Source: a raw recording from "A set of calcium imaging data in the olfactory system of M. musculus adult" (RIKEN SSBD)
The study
Two-photon GCaMP imaging in living adult mice of olfactory sensory neurons and of mitral/tufted cell dendrites in olfactory bulb glomeruli, under controlled nasal airflow. Series vary airflow rate, odor, dilution, and periodic versus continuous airflow.

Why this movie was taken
It is one trial of many, not chosen for what it shows. A tracheotomized mouse expressing GCaMP3 (brighter when calcium rises) receives octylamine 1:100 for 12 s, with artificial sniffing at one cycle per 0.6 s. Odor name, dilution, sniff cycle and cell type (mitral/tufted dendrites) are inferred. Stimulus times are not recorded; onset at about 55 s is inferred from other trials, which would put the end near 67 s. Both panels show the same 429 x 24 µm strip (0.66 µm per displayed pixel). Top: fluorescence, lightly smoothed. Bottom: dF/F against the 48-53 s mean, 4 µm blur: black no change, red +30%, yellow +80%, white +150% or more (clipped), blue -25%, cyan -50%. Frames are 0.106 s apart, each the mean of 3 scans, covering 48.0-75.8 s of an 81 s recording. Motion and bleaching are not corrected, and detector offset is not subtracted.

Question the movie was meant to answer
Does calcium signal in this strip change around the odor exposure, and if so where, when, and with what relation to the sniff cycle?

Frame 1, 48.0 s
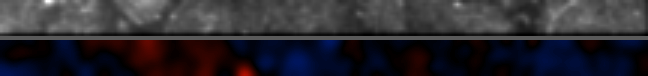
The tissue here is the glomerular layer of the olfactory bulb in a living mouse, where the apical dendrites of mitral and tufted cells (inferred to be the labelled type) carry GCaMP3. Each glomerulus gathers axons from sensory neurons that share one odorant receptor. Those axons release glutamate onto the dendritic tufts, while periglomerular and short-axon cells restrain both transmission and firing. Calcium enters the tufts through glutamate receptors and voltage-gated channels, so GCaMP3 reports synaptic drive and spiking together, smoothed over hundreds of milliseconds. Because the trachea is bypassed, a pump sets nasal airflow, and the experiment asks which glomeruli octylamine excites or suppresses, and whether calcium follows the 0.6 s sniffs.

About 7 s before the inferred odor onset, the dendrites appear to be at rest. Resting GCaMP3 fluorescence reveals mottled neuropil with brighter small profiles, probably dendrites or cell bodies, and darker gaps that could be vessels or unlabelled cells. Calcium signal lies near baseline, with a weakly raised stretch in one part of the strip, a small stronger spot at its edge, and slight dips elsewhere. Known mitral/tufted spontaneous and airflow-driven activity could produce such patches, but so could photon noise or slight brain motion, and one frame cannot separate these.

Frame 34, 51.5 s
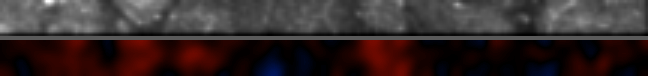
The dendrites are still in their pre-odor state, but they are not quiet: calcium swings by about 10-15 points in the strip's middle and in the far end beyond the wedge, once every 0.6 s, the inferred sniff cycle. Air movement without odor is known to lock sensory and output neurons to the sniff, partly through mechanosensitive sensory neurons (PMC7378796), so clean-air drive is the likely source. The middle crests about 0.1 s before the far end in each cycle, as glomeruli with different input timing would. Sideways movement does not share this rhythm, though pump-linked movement in depth remains possible.

A wedge of neuropil bounded by dark gaps, perhaps part of a glomerulus, joins only some sniffs. It crests near 48.4, 49.0, 50.2 and 51.4 s, but stays about 5-15% below its mean when crests are due near 49.6 and 50.8 s. Weak drive that sometimes fails, or periglomerular inhibition, could explain the skipped cycles.

The small strong spot seen at 48.0 s lasted a single frame and was probably noise.

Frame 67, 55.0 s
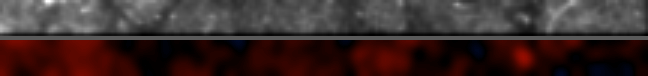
At the inferred odor onset, the dendrites show no clear odor response yet, and clean-air pulses continue at 0.6 s in the middle and far end. The main change is in the restless wedge, which drops out of this rhythm. Its crests shrink from about 10% at 51.5 s to 5% at 52.0 and 52.7 s, then it stays about 10-17% below its mean from 53.3 to 54.8 s, with only faint swings, and returns to baseline at 55.0 s. The far end meanwhile rises to about 10% at 53.9 s, so the dimming is local, which argues against a field-wide loss of signal. Waning sensory drive or periglomerular inhibition could hold calcium down in the whole tuft; movement in depth remains possible.

At 55.0 s the far end and the part of the middle toward the outermost compartment are about 10% up, which matches ordinary sniff crests and is not yet odor-specific.

A small profile in a dark gap brightens gradually from 54.4 s to 15-20%, as it did briefly near 49.5 s. It may be a separate active process, although dim resting fluorescence exaggerates its dF/F.

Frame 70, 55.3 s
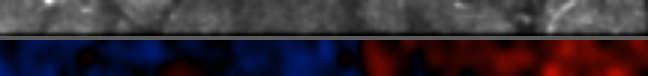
The far end and middle complete an ordinary clean-air cycle, while the outermost compartment starts to depart from it. Calcium in the middle falls from about 5% above its mean to 6% below, and the far end follows about 0.1 s later, from 10% above to 4% below by 55.3 s. This is the order and size of earlier cycles, so neither waning excitation nor new inhibition is needed to explain it.

The outermost compartment, crossed by a curved process and set off by its own dark gap, dips about 4% at 55.2 s, then jumps to about 11% above its mean within one 0.1 s frame. Its previous cycles were at their low point at this phase, so the rise runs against the airflow rhythm and may be the first octylamine-laden sniff. GCaMP3 can respond this quickly, with a limiting half-rise of about 35 ms in vitro (PMC4630588). The curved process also sharpens, as a shift in focal depth would produce, so persistence over later sniffs would favour odor drive.

The small profile in the gap stays raised throughout, so it is not single-frame noise.

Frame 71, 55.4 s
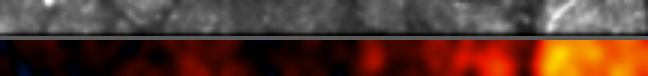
Mitral/tufted dendrites in the outermost compartment now seem to be strongly recruited, the first change well beyond the pre-odor fluctuations. Calcium signal climbs from about 10% to roughly 45-65% above its mean in 0.1 s, filling the neuropil up to the dark gap and highest beside the curved process. That extent, about 70 µm and cut off by the strip's end, would suit one glomerulus, whose tufts share the same receptor input. A synchronous glutamate volley, amplified by dendritic spiking and coupling between sister cells, probably drives the rise. About 0.4 s after inferred onset, this would fit the first odor-bearing sniff.

Across the gap, the neighbouring neuropil averages about 20%, with patches near 35%, so its tufts are also being recruited or receive weaker drive; scattered light could add a little. The far end and wedge return only to baseline and the neuropil beside the wedge reaches about 10%, no more than a clean-air crest.

The continued rise, with the process in place, makes the focal shift raised earlier less likely as the main cause; persistence remains untested.

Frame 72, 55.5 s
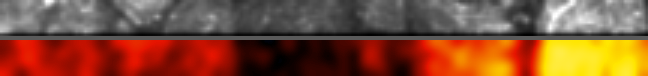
Octylamine, if the inferred onset is right, now seems to be recruiting several groups of mitral/tufted dendrites at different delays. The outermost compartment leads, climbing from about 50-75% to 80-100% above its mean. Its neighbour across the gap follows at roughly 40-60%, while the far half, including the once-restless wedge, jumps from near baseline to 25-35% in 0.1 s.

Between these active regions, about 75 µm of neuropil stays almost flat, with a sharp border toward the far half. Tufts there probably belong to a glomerulus whose receptor neurons bind octylamine weakly, or are held down by periglomerular inhibition. This quiet stretch argues against the uniform shared input suggested earlier, and against light scattered from the outermost compartment explaining the far rise. In other work, weaker receptor binding delays glomerular onset, which could explain the order here. One step cannot separate a lasting odor response from a sniff-linked transient, and local movement could still contribute to the far rise.

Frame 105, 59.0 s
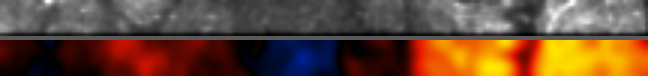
Octylamine drive, if the inferred onset is right, is now sustained in mitral/tufted dendrites on both sides of the dark gap, and it arrives as a train of sniff-timed pulses. The outermost compartment crests every 0.6 s, at about 105% (55.6 s), 125%, 117%, 102%, 93% and 88% (58.6 s), with troughs sinking from 90-95% to about 50%. Receptor adaptation and presynaptic inhibition of sensory terminals probably cause this decline. Its neighbour reaches 70% by 55.6 s and then holds crests of 74-83% with troughs of 50-60%, so it adapts far less.

The far end is recruited too, more weakly: its crests reach about 43% at 56.2 s and adapt to 21% by 58.6 s, with troughs near baseline. The wedge follows at 20-40%, less regularly. The neuropil beside the wedge pulses once with them, then gains a small sustained rise of 10-17% after 58 s.

The middle settles about 4% below its mean, 8% in its core. It mainly loses its clean-air crests, since its troughs go no deeper than before. Lateral inhibition could do this, but in other work such suppression mostly accompanied less glutamate from sensory axons (PMC8059884).

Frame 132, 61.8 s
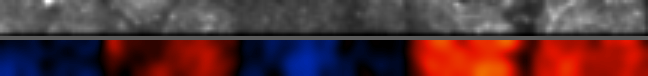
Mitral/tufted dendrites in both strongly driven compartments keep pulsing with the sniff cycle, while the slow level of the response sinks. In the outermost compartment, crests fall from about 72-75% above its mean near 59.5 s to 51% at 61.5 s, and troughs from about 40% to 25% at 61.8 s. The neighbour swings just as widely, about 20-30 points per sniff, as its crests ease from 77% to 58% and its troughs from about 47% to 36%. Continued receptor adaptation, or feedback inhibition onto sensory terminals, would lower both. The low values at 61.8 s are a cycle trough on top of that decline.

In the far end, crests of 18-24% until 61.0 s shrink to 8% at 61.5 s. The wedge peaks near 43% at 60.5 s and falls to 8% by 61.8 s, so the weaker responses fade first.

The neuropil beside the wedge behaves differently: it sits steadily at about 15-23%, and its sniff swings almost vanish between 59.6 and 61.4 s. A tonic drive, or opposing excitation and inhibition within each sniff, could flatten it. The middle stays about 4% below its mean.

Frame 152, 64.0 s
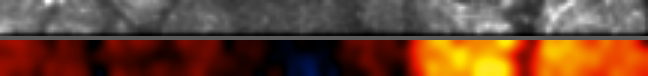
Mitral/tufted dendrites in the two strongly driven compartments are locked to the sniff rhythm. The outermost compartment crests at 62.2, 62.8, 63.3 and 64.0 s (44-51% above its mean) with troughs near 20-25% between. Its neighbour follows about 0.05 s later, swinging between 33-45% and 58-70%. Each inhalation probably brings a glutamate volley, with calcium only partly clearing in between. Crests have stopped falling, so adaptation seems to have levelled off.

The far end swings nearly in step, from about 7% below its mean to 15% above, no more than with clean air before the odor.

The neuropil beside the wedge now keeps the same rhythm in reverse: it rises to about 15-20% in each of the others' troughs and falls to about 5-8% at each of their crests. Before the odor it crested with the far end, so its timing has shifted by half a cycle. Sniff-timed inhibition cutting into a tonic excitation, or a slower sensory input, could reverse it. Opposite timing in adjacent compartments argues against field-wide brightness changes or a single whole-field motion, though local movement in depth is not excluded. The middle barely pulses, as before.

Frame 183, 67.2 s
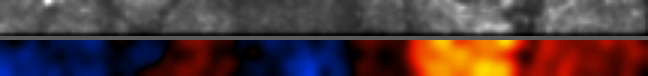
Octylamine still drives sniff-timed pulses in both responding compartments as the inferred odor end arrives. The outermost compartment is steady: crests of 49-52% above its mean recur every 0.6 s from 64.0 to 66.4 s, with troughs near 25%, and only the last crest (46% at 66.9 s) and trough (about 16% at 67.2 s) are lower. Waning odor may be starting to weaken its drive. The neighbour keeps the same timing but grows, with crests rising from 70% to 79% and troughs from about 48% to over 50%. Facilitating and adapting glutamate input can occur in different glomeruli for the same stimulus (PMC8059884), which could explain the contrast; bleaching or whole-field motion would not.

The far end loses ground from 66.3 s, its crests dropping from about 12% to 2% and its troughs to 10% below its mean. The neuropil beside the wedge continues its half-cycle-shifted pulses, between about 5% and 20%, with a deeper trough near 2% at 67.1 s. The middle stays flat at about 4% below its mean, without deepening.

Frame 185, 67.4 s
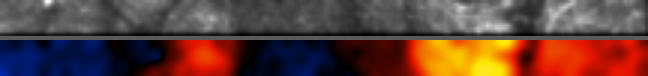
Mitral/tufted dendrites in the outermost compartment and its neighbour take up calcium on a new sniff. The outermost climbs from about 16% to 30% above its mean, and the neighbour bottoms at 52% at 67.3 s before reaching 67%, in their usual order. With the 0.6 s cycle this is the expected trough and rise, so sensory drive has not ended at the inferred offset; odor clearing slowly from the mucus could sustain it.

The steepest change is in the neuropil beside the wedge, from about 9% to 28%, with a compact core passing 40%. It crests here when its shifted rhythm predicts, ahead of the others, but higher than any of its crests since the first odor sniff. It is probably a separate tuft or part of one, and its drive is increasing or its inhibition is being released.

The far end stays 8-12% below its mean, arguing against field-wide brightening. The curved process sharpens again and a small focal shift could contribute, but it recurs at this phase of the cycle. The middle moves only from 8% to 3% below, within its usual small sniff swing.

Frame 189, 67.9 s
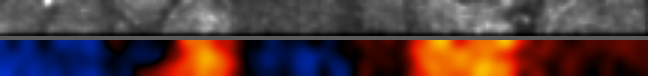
Odor drive to the outermost compartment is now failing, while its neighbour still answers the sniff fully. The outermost compartment crests at only about 31% above its mean at 67.6 s, against 45-52% in earlier sniffs, then falls to 7% at 67.9 s, lower than any trough since the response began. The neighbour crests at 76% and eases to 53%, a swing of its usual size. Odor clearing from the nose, with the outermost compartment's receptors needing more of it, would fit; local inhibition could also separate them.

The neuropil beside the wedge abandons its alternating rhythm for a sustained climb. It is due to fall near 67.7 s but instead rises from 28% to 45%, with a core near 65%. Rebound as odor-linked inhibition lifts could explain this, as could late odor drive; a matching focal shift is less likely because the adjoining wedge and far end do not brighten.

The far end lifts only to about 3% below its mean at 67.7 s and sinks again, and the middle stays about 3-7% down.

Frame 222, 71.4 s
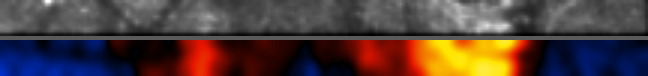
Odor-paced drive ends in this interval: the outermost compartment falls silent, while its neighbour stays active but stops pulsing. The outermost makes one last small crest (about 10%) at 68.1 s, reaches baseline by 68.4 s and drifts to 4-11% below. The neighbour gives a final full pulse to 83% at 68.2 s, then drops to 55-60%, and its swings shrink from about 25 points per sniff to a few. Yet its level climbs again, to about 73% by 71.4 s. Motion-made swings should have persisted while the tissue stayed bright, so the earlier pulses were probably sniff-timed input. Glutamate release that is tonic, or outlasts the odor, is known in some glomeruli (PMC8059884); self-sustained tuft depolarization is the alternative.

The middle regains its clean-air crests from 68.8 s, reaching about 10% with its pre-odor swing, so whatever suppressed it has lifted. Its part nearest the neighbour climbs from about 5% to 16-25%, highest away from the neighbour, which argues against scattered light.

Neuropil beside the wedge peaks near 49% at 68.5 s and declines to 22-27%, still pulsing half a cycle out of step with the far end.

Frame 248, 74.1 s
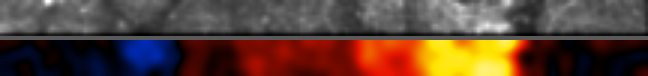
Well after the inferred odor end, mitral/tufted dendrites are still redistributing their activity, gradually rather than in steps. The neighbour across the gap holds at about 71-85% above its mean. Its swings are now under about 10 points and seem to crest roughly half a cycle from their odor timing, as if each sniff of clean air slightly lowered a sustained excitation; this is tentative. The adjoining part of the middle climbs from about 18% to 36%, touching 43% at 73.5 s, highest away from the neighbour, which again suggests its own tuft. The rest of the middle pulses with clean air between about 0 and 16%, around a level 7% above its pre-odor mean. Lingering octylamine, self-sustained tuft depolarization or rebound after inhibition could keep these levels up.

Neuropil beside the wedge fades steadily: its crests, still half a cycle shifted, fall from 28% at 71.6 s to 12% at 74.0 s and its troughs from about 17% to 3%. The wedge, raised to 12% at 71.8 s, sinks to 14% below.

The outermost compartment recovers from 10% below to its mean by 74.1 s, making bleaching an unlikely cause of its earlier dip and favouring transient post-odor suppression.

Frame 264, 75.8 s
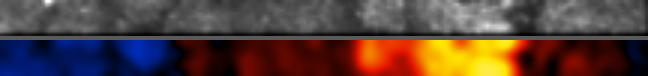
About 9 s after the inferred odor end, mitral/tufted dendrites are still in a redistributed state, with no general return to pre-odor calcium by the movie's end. The strongly driven neighbour stays at about 80-89% above its mean until 75.2 s, dips briefly to 66% at 75.4 s and recovers to 75-82%, without the large regular pulses it had during odor. The tuft-like part of the middle beside it holds at about 28-46%. Odor lingering in the mucus or self-sustained tuft depolarization could maintain both.

The rest of the middle keeps its clean-air rhythm, with crests of 11-16% at 74.1, 74.6 and 75.3 s and troughs of 0-4% between. Its swing matches the pre-odor one, but its level stays about 8% higher, so this is a small lasting rise with sniff pulses on top. The outermost compartment shows small swings of the same period and ends about 5% up; depth movement could add to such small signals.

Neuropil beside the wedge is nearly back to baseline, with faint half-cycle-shifted crests of 7-12%. The wedge stays about 6-15% below its mean and the far end pulses around 5% below, so recovery remains local.

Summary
Mitral/tufted dendrites (inferred cell type) receive glutamate from sensory axons in glomeruli, while local interneurons restrain both transmission and firing; GCaMP3 reports the summed calcium. Before odor, the middle and far end already swing by 10-15 points every 0.6 s, probably with clean airflow, and one wedge of neuropil skips some cycles. From 55.3 to 55.6 s the outermost compartment rises from about 10% to 105% above its mean, peaking near 125% at 56.1 s; its neighbour across a dark gap lags by about 0.07 s and plateaus near 75-83%. Both pulse by 20-35 points per sniff. The outermost adapts to crests near 50%; the neighbour eases to 58% and then grows again. The far end and wedge respond more weakly and fade by about 62 s, while the middle loses its clean-air crests. At 67.6-68.4 s the outermost response ends, and after 68.2 s the neighbour stops pulsing yet stays at 55-89% to the end. Neuropil beside the wedge rises to 49% at 68.5 s and fades by about 74 s, the middle's clean-air pulses return, and its part nearest the neighbour climbs to 28-46%.

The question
Yes, with limits. A large, local rise begins at 55.3-55.5 s and outlasts many sniffs; its timing fits a 12 s octylamine exposure, although stimulus times are inferred and one trial has no blank control. Sniff-locking is clear: at every-frame sampling, a 0.6 s rhythm persists before, during and after odor, with large pulses in the responding compartments from 55.6 to about 68 s. Timing differs by place: the middle crests about 0.1 s before the far end, the neighbour about 0.05 s after the outermost compartment, and neuropil beside the wedge is half a cycle reversed from about 61.5 s. These differences, and the neighbour losing its pulses while still bright, argue against pump motion as the main cause, but there is no airflow record and depth movement could add to small swings.

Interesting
First, the neighbour's calcium stays high for over 7 s after its pulses collapse at 68.2 s, while the outermost compartment falls silent. Tonic glutamate release from lingering odor or self-sustained tuft depolarization could explain this. I am confident of the change, unsure of the cause. Imaging glutamate and tuft calcium together would separate them.

Second, neuropil beside the wedge pulses with the other regions before odor, loses its pulses at 59.6-61.4 s, then pulses in reverse and climbs at odor offset. Sniff-timed inhibition on a tonic drive is one explanation; slower sensory input is another. I am confident of the reversal in this trial. Repeated trials with periglomerular cells silenced, or a different sniff rate, would test it.

Third, odor removes the middle's clean-air crests without deepening its troughs, and they return from 68.8 s around a slightly higher level. Lateral inhibition or reduced sensory glutamate could do this; other work favours the latter for many suppressed responses (PMC8059884). I am moderately confident; blank-air trials with recorded airflow would help.

